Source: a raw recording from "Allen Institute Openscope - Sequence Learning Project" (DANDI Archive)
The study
Head-fixed mice on a running wheel passively watch three 2 s natural movie clips (A, B, C) while two-photon microscopy images four visual cortical areas, two depths each. It asks whether cortical neurons come to predict a learned sequence (A-B-C), and whether this is common to several areas.

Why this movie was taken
It is one of many recordings, not chosen for what it shows. It comes from a random-order session after three training sessions, 43 min in. Mouse 703100 (male, 143 days, Cux2-CreERT2;Camk2a-tTA;Ai93) has GCaMP6f, brighter when a cell fires, in upper-layer excitatory neurons; the plane is posteromedial visual cortex (PM), 157 µm deep. Left: fluorescence. Right: dF/F against each pixel's median in this clip, 0% black to +94% white; flickering speckle is noise. 161 frames over 59.58 s (about 0.37 s apart, each averaging 4 raw frames, so brief events are blurred); pixels 1.19 µm. Clips or grey screen change every 2 s, from 0.8 s on; grey starts at 4.8, 6.8, 10.8, 12.8, 18.8, 30.8 and 52.8 s. The mouse runs throughout (3 s means 20-30 cm/s). Motion-corrected by the authors; smoothed; steadily active cells may look dark on the right.

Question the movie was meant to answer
Which cells in this plane change their activity, when, and is there any relation to the clips, grey screen or running?

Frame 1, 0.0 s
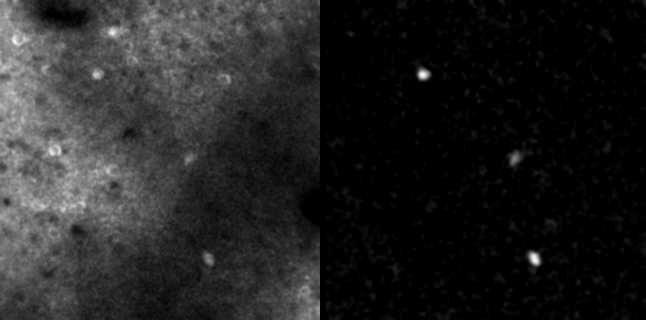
This is a patch of upper layer 2/3 in PM, a higher visual area that receives input from V1 and other visual areas. Its excitatory pyramidal neurons carry GCaMP6f. When one fires, calcium enters through voltage-gated channels, binds the sensor and brightens the soma, then decays over several hundred milliseconds, so the signal trails the spikes. Local inhibition normally keeps firing here sparse, and running can raise or lower a cell's gain. The experiment asks whether clip order shapes these responses; with order now random, a learned A-B-C prediction would often be violated.

At this moment only a few neurons are clearly above their own baseline: one soma below and to one side of the large dark, probably vascular, gap and one far across the field are strongly active, while a third between them, on the edge of the dim band, is weaker. Several ring-shaped somata, their nuclei excluding the sensor, are bright in raw fluorescence but absent from dF/F, so they sit near their usual level, which could mean high expression or steady firing. The dim band is probably shadowed by an overlying vessel, so quiet cells there are harder to see. By the stimulus record, clip C has been playing for 1.2 s, so these cells may be responding to its scene, but one frame cannot separate that from spontaneous firing.

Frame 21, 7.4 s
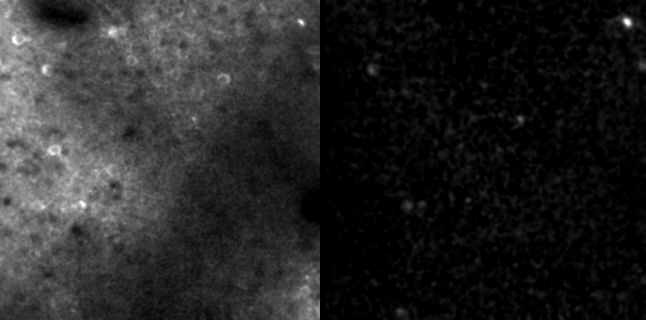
PM activity passes through a changing handful of neurons rather than rising across the population. The three cells active at the start are back at baseline by 1.1 s, as expected when firing stops and GCaMP6f releases calcium. A dim-band soma at 0.4 s and a far-side cell at 0.7 s carry the last of clip C. Late in clip A, at 2.6 s, a small two-lobed structure lights up; its size suggests a dendrite or the edge of a cell rather than a full soma.

At 4.8 s two well-separated somata are strongly active just as clip B gives way to grey. Retinal-to-cortical delay and sensor lag mean their spikes must largely belong to B. By 5.2 s, 0.4 s into grey, two other neurons rise together: one directly below the vascular gap and one far from it. The far one is quiet by 6.3 s; the one below the gap fires for over a second and is weak by 7.4 s, when a small source near the far corner is bright.

Grey therefore does not silence this plane, and it recruits two cells almost at once. They could be driven by uniform luminance, released from clip-evoked inhibition, or responding to B's disappearance; one grey onset cannot separate these from spontaneous firing or running-related drive.

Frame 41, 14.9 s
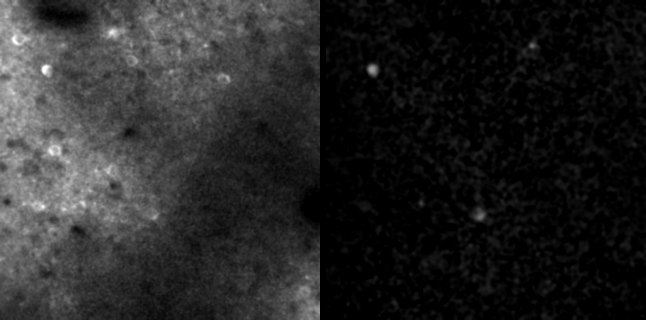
The soma directly below the vascular gap now stands out as a possible grey-preferring neuron. Active since 0.4 s into the first grey period, it dips around 7.4 s and surges again at 8.2-8.9 s, when calcium also fills a thin proximal process, probably reflecting a burst. By 10.1 s, 1.3 s into clip B, it is at baseline. In the next grey period it is weak at 11.2 s, strong from 11.5 s, weak at 13.8 s and back above the display limit by 14.5 s; at 14.9 s it is falling as B starts. Firing that waxes and wanes through 4 s of grey is more than a brief offset response. Clip-evoked inhibition or a preference for uniform luminance could explain it, though one intervening clip cannot exclude spontaneous firing.

A second cell rises at both grey onsets, 5.2 and 11.2 s, but fades within about a second, as an onset or offset response would. A corner neuron does the opposite, strong 1.3 s into B at 10.1 s and quiet by 10.8 s. The upper neuron that fired as the first B ended fires again at 10.8 s, as this B ends, a first hint of locking to clip content. Running continues throughout, so it alone does not explain these alternations.

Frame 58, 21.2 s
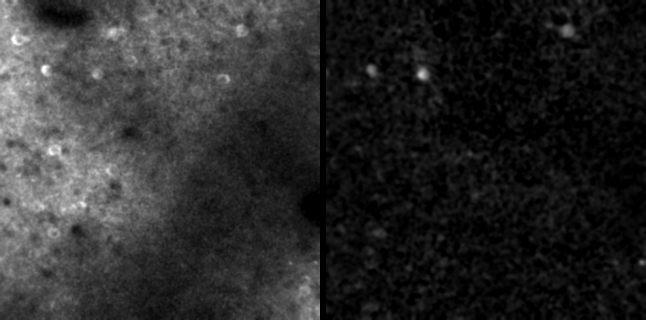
PM replays the same neurons at the same moments of repeated clips. The corner cell fires 1.2 s into B at 16.0 s, as it did 1.3 s into the previous B, and the upper neuron again peaks as B ends, at 16.8-17.1 s. Clip A then recruits a far-edge cell (17.1 s), a small upper source (17.5 s) and, 1.8 s in, the two-lobed structure (18.6 s), matching 1.1, 1.5 and 2.6 s in the first A. Spontaneous firing would hardly keep this order, so these cells probably follow moments of the changing scene.

The candidate grey-preferring neuron also repeats. It is at baseline by 16.0 s, quiet through A, then very strong at 19.0 s, 0.2 s into grey, with calcium filling its processes. It lasts through grey and is weak at 21.2 s, 0.4 s into clip C, as expected of residual calcium. Either clips suppress it, probably through local inhibition, or uniform luminance drives it. The briefer grey-onset cell fires beside it at 19.0-19.4 s, for a third time. Another soma seen at 19.0 s has faded by 20.1 s, when a different one fires in grey.

At 21.2 s a soma next to the upper neuron lights. A faint diffuse rise then could be neuropil activity or a small change of depth, as the tissue has not shifted sideways.

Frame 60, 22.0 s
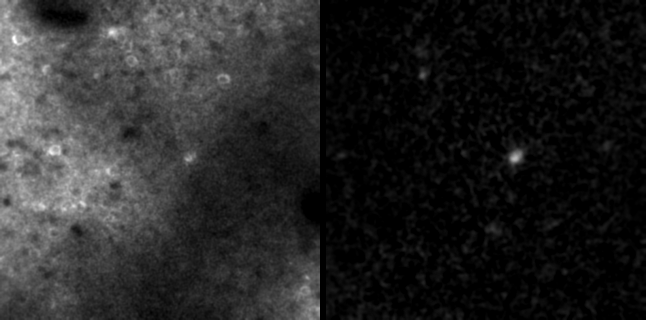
Within clip C, which began at 20.8 s, activity passes between single neurons, as expected if each responds to a different moment of the changing natural scene. A soma below and to one side of the vascular gap, already active at 21.2 s, peaks at 21.6 s, 0.8 s into the clip, and has almost faded by 22.0 s. A neuron on the edge of the dim band was near baseline at 21.6 s and is strongly active at 22.0 s, 1.2 s in. The quick rise and fall suggest short bursts, and running continues throughout. The same two somata were active together at 0.0 s, 1.2 s into the previous C, so this looks like a return to the same scene, although the earlier clip's start was not recorded.

The candidate grey-preferring neuron nearby keeps falling, to a trace at 21.6 s and baseline at 22.0 s, which supports reading its earlier signal as residual calcium after spiking stopped. The upper soma fades similarly, so its spikes probably came around the change from grey to clip. The faint diffuse rise did not last.

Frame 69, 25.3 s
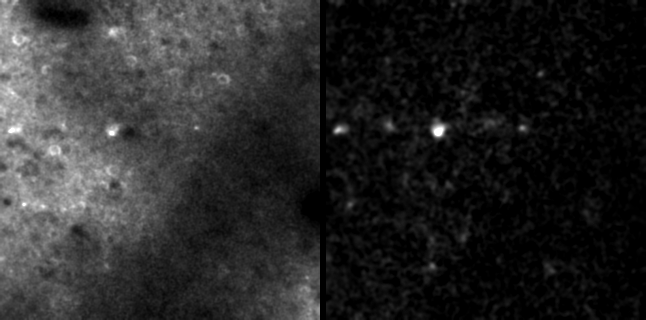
PM hands activity from one small set of neurons to another across clips C, A and C, and much of it repeats earlier passages. As the first C ends, a dim-band soma (22.3 s) and then a far-side cell with processes (22.7 s) follow the edge neuron, the same pair that fired at 0.4 and 0.7 s in the previous C. Clip A then recruits the far-edge cell again at 23.1 s, 0.3 s in. Two other sources, a ring-shaped soma and a small lower one, light at 23.5-23.8 s.

At 24.6 s, 1.8 s into A, the two-lobed structure and an upper soma light for the third A in a row. A ring-shaped soma, only faint in the earlier two, joins strongly with calcium along a thin process, probably from a burst. By 25.3 s all three have largely faded. Timing thus stays fixed while response size varies.

At 25.3 s, 0.5 s into the new C, one soma beside a dark patch is very bright, with several weaker sources in its scan row. The tissue has not shifted sideways, though a brief change of depth is possible. The soma below and to one side of the vascular gap, active in the two previous Cs, is silent, so clip content does not guarantee a response.

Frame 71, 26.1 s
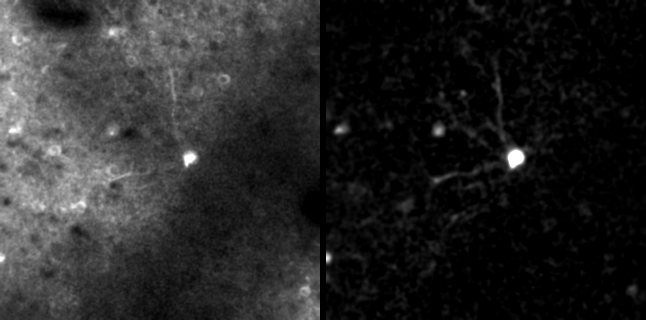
One neuron beside the dim band fires what is probably a strong burst. It is faint at 25.7 s, 0.9 s into clip C, and by 26.1 s exceeds the dF/F display limit, a jump within one frame step. Its dendrites light up with it, two of them traceable for roughly 100 µm. Spikes travelling back from the soma probably open voltage-gated calcium channels along these branches, though local dendritic spikes could contribute; this sampling cannot show which came first. The branches seen all lie toward the brighter tissue, and shadowing could hide those on the dim side.

This is the edge neuron that was also active 1.2 s into the two earlier Cs, at 0.0 and 22.0 s. A third return at almost the same moment favours drive by that part of the clip over spontaneous bursting, and its much larger response now shows that the gain varies from one showing to the next.

The soma bright at 25.3 s is still strong at 25.7 s and clearly weaker by 26.1 s, while the source at the near edge persists. Lasting this long, they are active structures; only the brief far source, gone by 25.7 s, could be a passing change of depth.

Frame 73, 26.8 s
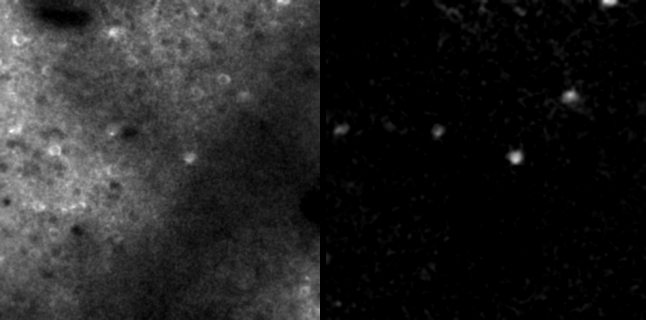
The bursting neuron beside the dim band has probably stopped firing and is clearing calcium, its dendrites first. Its branches fall into the noise by 26.4 s while the soma still exceeds the display limit, and by 26.8 s the soma has dropped well below it. Thin dendrites have more membrane per volume, so pumps can clear them faster than the soma. Their signal also started weaker, however, so an equal decay could hide them sooner. Either way, this fits one brief burst rather than sustained firing.

Meanwhile other cells take over in the order seen before. A neuron deep in the dim band is weakly active at 26.4 s, 1.6 s into clip C, and a soma along the band's border at 26.8 s, 2.0 s in, with a source at the field's edge. The first two followed the edge neuron in the same order at the end of both earlier Cs. Clip A is only just starting at 26.8 s, so their spikes probably belong to C's last moments. The soma first bright at 25.3 s remains weakly active, perhaps through a few continuing spikes.

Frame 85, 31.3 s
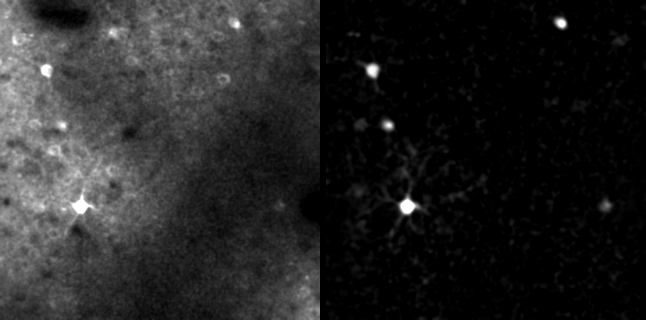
PM passes through clips A and B, then brings several neurons to strong activity as grey returns. A small upper source lights at 27.6 s, 0.8 s into A, and the two-lobed structure at 28.7 s, 1.9 s in, as in every A so far. Within B different cells appear at 29.0, 29.8 and 30.5 s; the last is the upper neuron that fires as each B ends, and it stays near the display limit until 31.3 s.

At 31.3 s, 0.5 s into grey, the candidate grey-preferring neuron below the vascular gap is very strong again, having been quiet at 30.5 s; a fourth grey period strengthens that link. Farther from the gap, another neuron, also quiet at 30.5 s, exceeds the display limit and fills dendrites on several sides, probably from a burst whose spikes spread back into the branches. It had risen more weakly in each earlier grey period, at 6.3, 12.7 and 19.7 s, so it too may be grey-driven. A soma between them is active at both 29.0 and 31.3 s, each soon after a change, so it may signal transitions. Running continues throughout, so running alone does not explain this timing.

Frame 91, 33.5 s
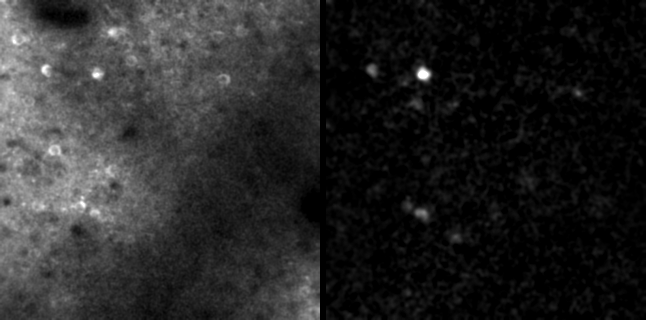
Two neurons that were strongly active at the start of this grey period now stop at different times. The bursting neuron loses its dendritic signal almost entirely by 31.7 s, yet its soma stays above the display limit until 32.8 s, then falls by 33.1 s and is nearly at baseline by 33.5 s. At that clearance rate a single burst could hardly have lasted so long, so it probably kept firing through much of grey. Its fall as clip C begins suits grey drive or clip-evoked inhibition; its rises in the three earlier grey periods were briefer and weaker.

The candidate grey-preferring neuron instead drops by 32.4 s, before grey ends, and remains faintly active 0.7 s into the clip. Clip suppression therefore cannot explain this decline; adaptation or waning drive could. The soma between them dims, then rises again at 32.0 s, mid-grey, which weakens my transition-signal suggestion.

At 33.5 s, 0.7 s into C, the soma below and to one side of the vascular gap fires strongly, the neuron that peaked 0.8 s into an earlier C at 21.6 s. A neighbour of the bursting cell, briefly active at 32.0 s, returns weakly.

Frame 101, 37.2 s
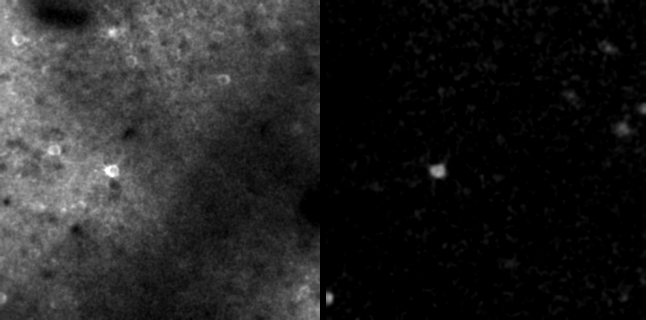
PM shows clip C twice in a row here, and several neurons repeat the same firing order. The soma below and to one side of the vascular gap, strong 0.7 s into the first, is near baseline by 34.3 s, then very strong again at 35.4 s, 0.6 s into the next. A dim-band soma follows late in each clip, at 34.3 and 36.5 s, and a far-side cell with a faint process or diffuse halo appears at 34.6 and 36.5 s. The same order ran through the C that began at 20.8 s, so these cells probably respond to successive moments of that scene.

The match is incomplete: the edge neuron that burst in the two preceding Cs barely responds, and an upper soma and small neighbouring sources join only at 35.4 s. In V1, neurons answer repeated natural movies in brief episodes fixed in time but variable in size, at least across weeks (PMC8397750), and something similar may hold here over seconds.

The candidate grey-preferring neuron stays quiet after 33.5 s, as expected without grey. At 37.2 s, 0.4 s into clip A, a different ring-shaped soma is strongly active with calcium in short processes, probably from a burst.

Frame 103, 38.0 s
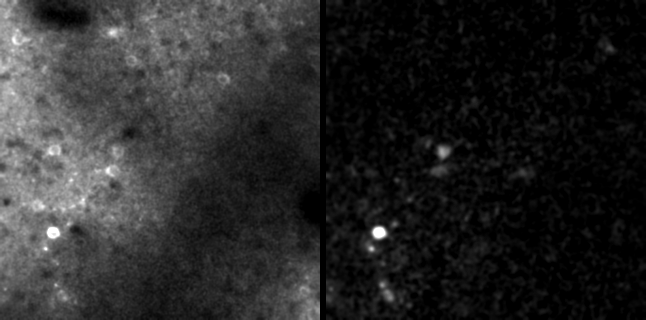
PM hands this clip's activity from one bursting neuron to another. The ring-shaped soma stays strong at 37.6 s but has lost its processes, and by 38.0 s only weak signal remains, as expected if it stopped firing and is clearing calcium. A lower soma, absent at 37.6 s, exceeds the display limit at 38.0 s, probably after a burst within that frame step.

Small spots line up on both sides of the new soma, and the nearest are probably its dendrites crossing this thin plane. Two farther ones are not: one was already lit at 37.6 s, and both had fired in an earlier clip A without this soma, at 23.5-24.2 s. They are probably other cells or processes driven by A. A soma beside the ring-shaped cell also joins at 38.0 s. A faint diffuse rise, mostly around the bursting soma, could be neuropil activity or a small change of depth; the tissue has not shifted sideways.

The soma below and to one side of the vascular gap, strong 0.6-0.7 s into both previous clips, does not appear 0.8 s into this one. Those were clip C and this is clip A, so it follows content rather than a clock from clip onset.

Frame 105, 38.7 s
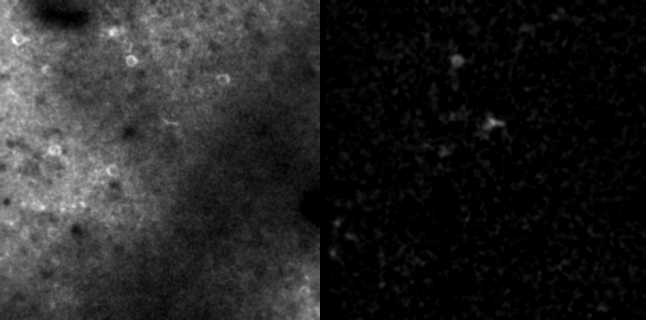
PM again passes firing between single neurons late in clip A, and the last strong signal sits in a process-like structure rather than a soma. The lower bursting neuron falls from above the display limit to weak signal by 38.4 s and baseline by 38.7 s, as expected if a brief burst had ended. The spot closest to it vanishes in the same step, which supports reading that one as its dendrite.

The soma beside the ring-shaped cell instead peaks at 38.4 s, when a thin process runs from it toward a spot several soma diameters away. By 38.7 s the soma is only a trace, but that spot is brighter and branched. It is the two-lobed structure that lit 1.8-1.9 s into all four earlier A clips, at 2.6, 18.6, 24.6 and 28.7 s, while this soma stayed dark. It is therefore most likely another neuron's dendrite or the edge of its soma, tuned to the end of A, and the alignment with this soma's process is probably chance.

An upper ring-shaped soma joins at 38.7 s, 1.9 s into the clip, as it did late in earlier As, so its spikes belong to the clip's last moments.

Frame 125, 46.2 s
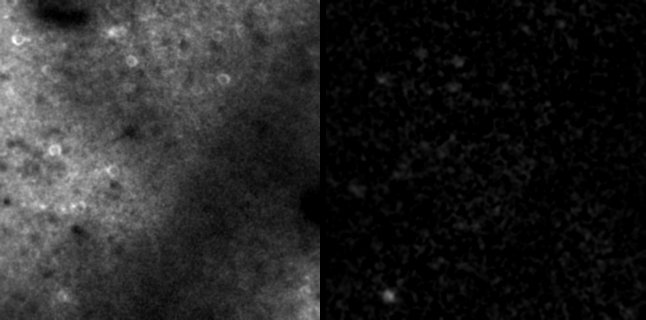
PM sees clip B three times running, then A, and it replays much the same firing order in each B. A lower soma fires 0.2-0.4 s in (39.1, 41.0 and 43.2 s), and a corner neuron 0.7-0.9 s in (39.5, 41.7 and 43.6 s). The upper far-side neuron starts before each B ends and peaks around the change, at 41.0, 42.8 and 44.7 s. Between these moments the plane is almost silent, for example at 40.2 s. Response size varies: the corner and lower cells are moderate in the first two Bs and very strong in the third, when a near-edge neuron also fires strongly at 43.6 s.

The upper neuron fires this way whether B or A comes next, and did so earlier before grey. That fits the closing scene of B better than anticipation of one particular next item. The near-edge neuron and the corner cell have largely cleared calcium by 45.1 s.

Clip A then recruits its far-edge cell at 45.1 s and its small upper source at 45.8 s; a lower ring-shaped soma, also active late in two earlier As, is the clearest at 46.2 s. The two-lobed structure was dark until then. With running throughout, running alone cannot produce these clip-timed handovers.

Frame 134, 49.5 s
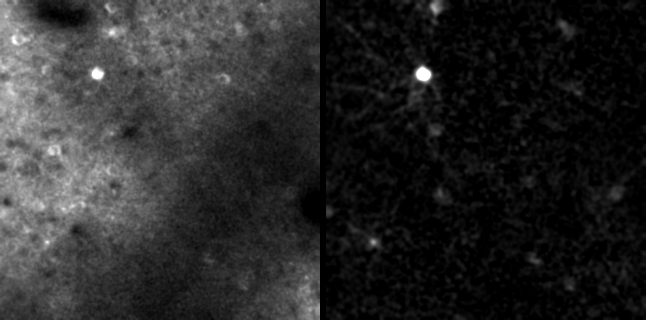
PM finishes clip A, runs through B and enters C, and each part recruits cells it recruited before. At 46.5 s, 1.7 s into A, the upper soma, the ring-shaped soma and the two-lobed structure light together for the sixth A. Early in B, at 47.3 s, the corner neuron exceeds the display limit and calcium fills a nearby process. It stays bright at 47.7 s, while two lower somata drop sharply within that one step, suggesting longer firing in the corner cell. The upper far-side neuron again peaks as B ends, at 48.8-49.2 s. The candidate grey-preferring neuron is briefly and moderately active at 46.9 s without any grey, so grey is not its only trigger.

At 48.4 and 49.2 s, small bright cores with diffuse halos appear, probably out-of-focus neurons or dendrites crossing this thin plane.

At 49.5 s, 0.7 s into C, the neuron below and to one side of the vascular gap saturates from nothing in one frame step. Its branches light on several sides, probably through back-propagating spikes. It lies exactly where a soma fired at the same moment of C at 21.6, 33.5 and 35.4 s, so it is almost certainly the same neuron, driven by that scene.

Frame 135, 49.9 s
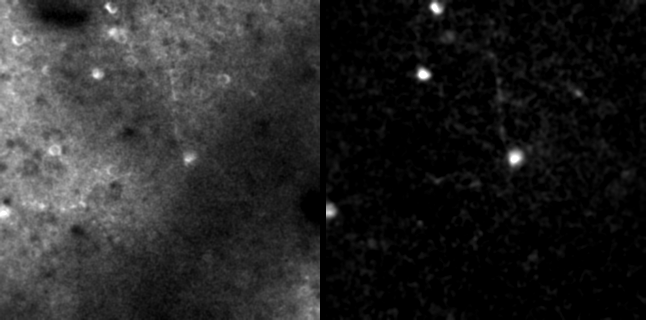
PM hands clip C's activity from one bursting neuron to another. The neuron below and to one side of the vascular gap has probably stopped or slowed its firing by 49.9 s: its branches are back in the noise and its soma is smaller and dimmer, though its core is still near the display limit. This repeats the dendrites-first fade of 26.4 s.

A soma on the edge of the dim band, undetectable at 49.5 s, is now very strong 1.1 s into the clip. A thin, slightly beaded process runs from it for more than 100 µm into the brighter tissue, probably a dendrite filled with calcium by back-propagating spikes. Apical trunks usually rise toward the surface, so this is more likely a basal or oblique branch lying in the plane. The soma and this branch lie exactly where those of the 26.1 s burst did, so it is the same neuron, again firing just over 1 s into C.

Two other somata, beside the gap and at the near edge, climb from weak to strong. With the same two main cells in the same order as in the C at 20.8 s, these staggered onsets fit responses to successive moments of the scene.

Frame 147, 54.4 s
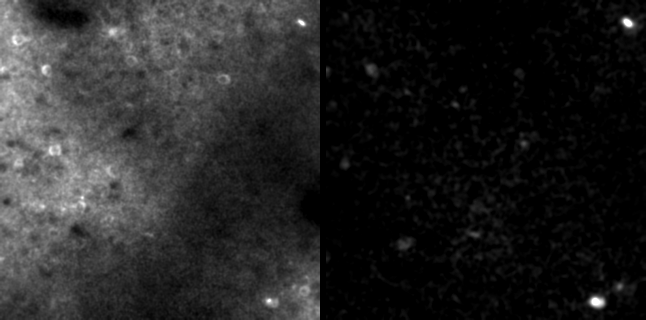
PM replays one firing order in two successive showings of clip C. After the neuron below and to one side of the vascular gap burst 0.7 s into the first, the edge neuron followed at 1.1 s, and the far-side cell with short processes at 1.8 s (50.6 s). In the second C the gap neuron is only moderate at 0.6 s (51.4 s), but the edge neuron exceeds the display limit from 1.0 s (51.8 s), fills the same long dendrite and stays there until 52.5 s. A second bright soma joins it at 52.1 s. The far-side cell is back at 52.9 s, 0.1 s into grey, so its spikes belong to the clip's end. The order is that of earlier Cs, while the strength of each cell changes from showing to showing.

Grey then leaves the plane nearly quiet at 53.6 s. The candidate grey-preferring neuron rises only weakly, at 53.2 and 54.4 s, against saturation in four earlier grey periods, so grey does not reliably drive it. Instead, two far corner neurons are strong at 54.4 s, through spontaneous firing or grey drive; the upper one also fired in grey at 7.4-8.2 s, and only the lower was faintly active at 53.6 s.

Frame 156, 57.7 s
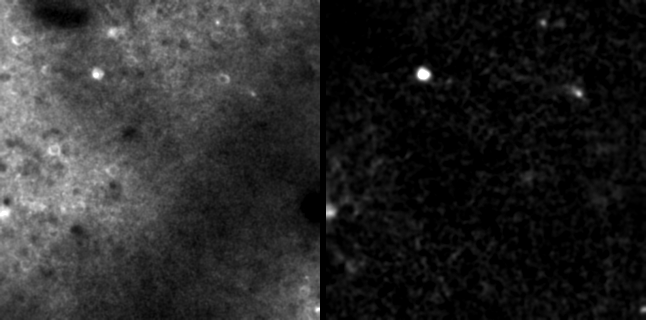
PM goes from two corner neurons in late grey through clip B, then to a strong burst in C. The lower corner cell is only a trace by 55.1 s, while the upper one fades more slowly, suggesting longer firing. B then replays its familiar order: a soma bordering the dim band is very strong at 55.1 s, 0.3 s in, the opposite corner cell fires at 55.5 s, another corner cell at 56.2 s, and the upper far-side neuron climbs at 56.6 s and saturates as B ends. Each has done the same in earlier Bs. The bordering soma is gone by 55.9 s, as expected after a brief burst. A small elongated source beside it lights both before and after it, so this is probably a separate cell or dendrite.

At 57.3 s, 0.5 s into C, the neuron below and to one side of the vascular gap saturates and stays saturated at 57.7 s, probably through continued firing. It lies where the earlier C bursts did, so it is very probably the same cell, and it stayed silent throughout B. That fits tuning to C's content rather than a clip-onset clock. A near-edge soma and a far-side process join at 57.7 s.

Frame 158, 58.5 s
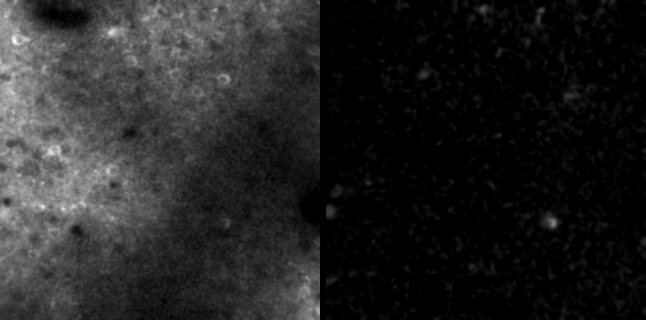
PM passes activity from the neuron below and to one side of the vascular gap to a cell deep in the dim band as clip C runs out. The gap neuron falls from saturation at 57.7 s to weak signal at 58.1 s and a trace at 58.5 s, so its firing probably stopped soon after 57.7 s and GCaMP6f is releasing calcium. The near-edge soma stays strong through 58.1 s and dims only by 58.5 s, suggesting it fired a little longer. The far-side process is already lost in the noise at 58.1 s, consistent with a brief event.

A ring-shaped soma in the dim band is barely detectable at 58.1 s and moderately active at 58.5 s, 1.7 s into the clip. It is the cell that has been active late in every C so far and in no other item, which strongly supports content locking. The edge neuron, which followed the gap neuron at 49.9 and 51.8 s, does not fire strongly here. The clip therefore sets when each cell may fire, while something else, such as internal state or gaze, probably sets whether and how strongly it does.

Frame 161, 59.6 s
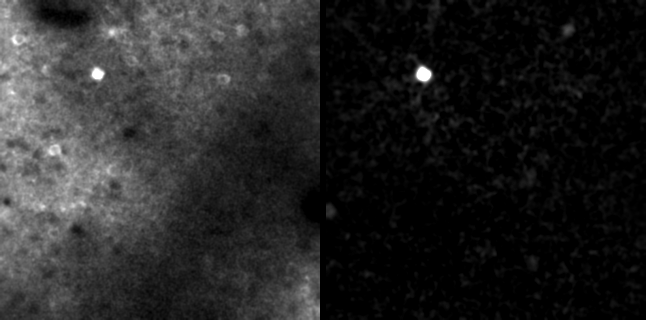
PM restarts the burst of the neuron below and to one side of the vascular gap, 0.4 s into a new showing of clip C. Its trace from the last C is gone by 58.8 s, then it is very strong at 59.2 s and larger and saturated at 59.6 s, so firing probably continued across both frames. The signal returns exactly where the 58.5 s trace lay, so this is the cell that saturated 0.5 s into the previous C. Any dendritic signal is barely above noise.

Before that, the dim-band soma has faded by 58.8 s, when the diffuse far-side cell fires just as one C gives way to the next, so its spikes belong to the first one's end. Gap neuron, dim band, then far side is the order of the two Cs at 33.5-36.5 s, and the same cells carry it. Repeated content is therefore the best explanation; with running steady throughout, running does not explain this timing.

